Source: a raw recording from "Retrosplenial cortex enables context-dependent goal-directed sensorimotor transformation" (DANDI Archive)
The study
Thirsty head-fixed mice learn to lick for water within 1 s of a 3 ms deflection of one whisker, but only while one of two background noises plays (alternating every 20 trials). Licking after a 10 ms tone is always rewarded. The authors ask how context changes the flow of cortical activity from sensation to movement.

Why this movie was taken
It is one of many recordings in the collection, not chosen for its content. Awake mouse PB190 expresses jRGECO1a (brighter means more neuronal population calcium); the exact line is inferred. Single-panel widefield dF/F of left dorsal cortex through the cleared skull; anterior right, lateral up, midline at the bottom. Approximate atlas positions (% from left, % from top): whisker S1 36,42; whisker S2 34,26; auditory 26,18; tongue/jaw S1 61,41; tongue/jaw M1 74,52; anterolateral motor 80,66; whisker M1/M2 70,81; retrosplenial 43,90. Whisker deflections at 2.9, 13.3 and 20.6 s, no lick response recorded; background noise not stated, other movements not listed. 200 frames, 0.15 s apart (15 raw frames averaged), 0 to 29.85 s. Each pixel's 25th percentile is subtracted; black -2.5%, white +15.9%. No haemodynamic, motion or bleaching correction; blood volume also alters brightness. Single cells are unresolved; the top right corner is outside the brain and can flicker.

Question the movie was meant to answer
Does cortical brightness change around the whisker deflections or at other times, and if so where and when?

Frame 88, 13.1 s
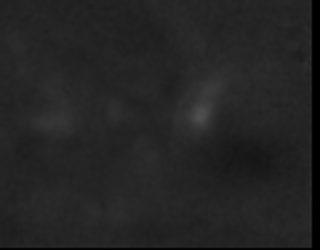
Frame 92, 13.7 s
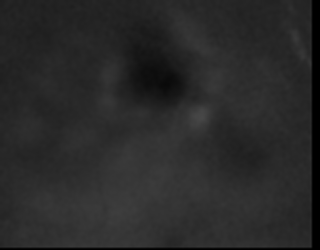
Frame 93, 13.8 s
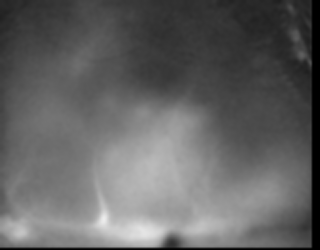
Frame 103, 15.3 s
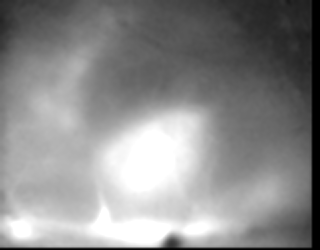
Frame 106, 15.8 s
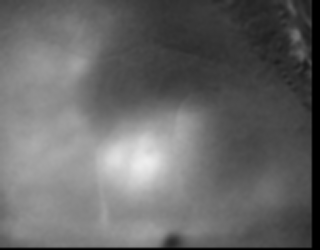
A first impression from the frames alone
Orofacial cortex alternates between bursts and pauses at a roughly repeated interval, too slow for single licks. Seen, from frames and notes: bursts fall near 11.0, 11.7-12.0, 12.8 and 13.5 s, and again near 22.1-22.4, 23.1, 23.9 and 24.6 s. Many intervals are near 0.7-0.8 s, although extra bursts (13.2, 22.7 s) break the regularity. Pauses at 10.7, 17.7 and 23.6 s go below the display floor. Established: rhythmic licking in mice runs at several Hz, which 0.15 s averaging would mostly smooth out, so each burst could be at most a group of licks. Inference: the bursts could be bouts of mouth movement, or local on/off cortical states near 1 Hz in a quietly awake animal. The pauses would then be a brief loss of firing rather than a return to rest.

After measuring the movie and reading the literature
Irregular local bursts and pauses in mouth cortex
With no lick response recorded, the mouth area of this mouse's cortex repeatedly brightened and dimmed within fractions of a second, but no regular 0.7-0.8 s rhythm could be shown, and the cause, mouth movement or a resting brain state, was not tested.

What could not be tested comes first: there is no jaw, pupil, lick-sensor or 100 Hz signal here, so the cause of these bursts is not established.

Seen: mouth-related sensorimotor cortex brightens and darkens abruptly between broader events. Tongue/jaw S1 swings from the display floor to 5-7% dF/F, moving up to 6.7% in one 0.15 s frame. There are 19 quiet bursts of at least 2%, and in 19 of 19 retrosplenial cortex rises by at most 0.9% (partly circular, since quiet frames were chosen by low retrosplenial signal). One tdTomato clip shows a single such burst and a fast SD of 0.26 against 1.62.

The excess in mouth cortex holds in 2 of 5 calcium clips, PB190 here and PB186; it is absent in the same mouse's other clip and in PB187 and PB185. Both positive clips are late in their sessions, but so is the negative PB185 clip, so no session-time rule is claimed.

The repeated interval fails. First-bout intervals are more variable than smoothed noise (p=0.87); the second bout is only marginal in a window chosen after viewing. Across quiet stretches 16 intervals give p=0.38, and autocorrelation p=0.22. The autocorrelation test does find an injected 0.72 s rhythm of 1.5%, but not of 1%; the interval test missed every injection. Averaging matters: broadband noise processed as this movie was gives a median interval of 0.9 s, and 5-5.5 Hz activity aliases to 0.6-0.75 s. Averaging cannot create bursts, but can set their apparent spacing; the baseline subtraction and black level clip the deepest dips. The excerpt is one half-minute. Bright and dark patches also move, so this is not one region toggling.

Cause (inference): irregular low-frequency fluctuation of a quiet animal, about 50%; small mouth movements, about 35%. Four of 4 rewarded licks in two other clips raised retrosplenial cortex by 6.5-9.3%, unlike these bursts, which argues against ordinary rewarded licking but not twitches. The out-of-brain corner follows the bursts (signed r=0.67), which counts against a purely local reading; its texture does not move with them (r=0.02), suggesting light spread rather than displacement. A whole-clip vessel index correlates 0.46, but local vessel contrast in quiet epochs only 0.13. 'Loss of firing' is untested: fluorescence falls, but silence cannot be read from it.

The nearest paper opened, Jacobs et al. 2020, found stronger 3-6 Hz fluctuation in disengaged mice, largest in somatomotor cortex. Only the orofacial placement is left as new. The source paper reports pre-stimulus correlation among orofacial areas, not bursts or timing, in the passages read.

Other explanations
1) Small orofacial movements, about 35%. Test needed: jaw/whisker video; not available. For: right territory; S1, M1 and ALM covary at zero lag. |Change| in tongue/jaw S1 correlated 0.65 with |change| at the corner in quiet epochs; signed corner r=0.67. But corner texture change, which would show displacement, does not follow (r=0.02), so spread of cortical light is likelier than motion there. Against: unlike 4 of 4 rewarded licks, bursts lack a retrosplenial rise; but rewarded licks include water and arousal, so twitches are not excluded.
2) Haemodynamics, displacement, lamp, about 5%. Against: one tdTomato clip, fast SD 0.26 and nearly uniform; local vessel contrast r=0.13; no duplicates. For: whole-clip vessel index r=0.46, 0.24 in quiet epochs; corner r above. Blood may add to the 17-18.5 s undershoot.
3) True ~1.3 Hz rhythm, about 5%: not found; under about 1.5% amplitude not excluded.
4) Aliased faster rhythm, about 5% alone: simulated 5-5.5 Hz activity averaged as here gives median intervals 0.6-0.75 s, keeping 21-31% of amplitude. Large amplitudes make this less likely; only raw frames can tell.
5) Stimulus response, under 3%: bursts start before 13.3 and 20.6 s. The 13.35 s dip could be whisker-evoked suppression, n=1.

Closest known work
Nearest: PMC7758730 (Jacobs et al. 2020, passages opened): widefield calcium in task mice; 3-6 Hz fluctuation stronger before missed trials, global, largest in somatomotor (barrel) cortex. Same: widefield calcium, task mice, somatomotor emphasis. Differs: 58 experiments, 3-6 Hz, barrel cortex; here orofacial, below 3.3 Hz, single clips, engagement unmeasured. What is left as new: only the orofacial placement in 2 of 5 clips.
PMC5401891 (Shimaoka 2017, passages opened): voltage slow waves toward awakening; introduction reviews local active/silent alternation in resting wakefulness.
PMC8285666 (Esmaeili 2021, passages opened): whisker-evoked orofacial suppression, stimulus-locked, in expert hit trials; not spontaneous.
PMC4686423, PMC6342525, PMC12632314 (abstracts only): local slow waves or induced on/off periods.

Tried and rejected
Regular rhythm (spectra, interval CV, autocorrelation, injected controls): not supported; small rhythms not excluded. The 156 interval p of 0.0 is an artefact (2 intervals, CV undefined). Late-session rule: dropped as a claim, since 011 is late without orofacial excess. Lead-lag: zero at 0.15 s sampling, so no direction. Displacement by corner texture and vessel contrast, and duplicate frames: rejected. Laminar silence: not testable.

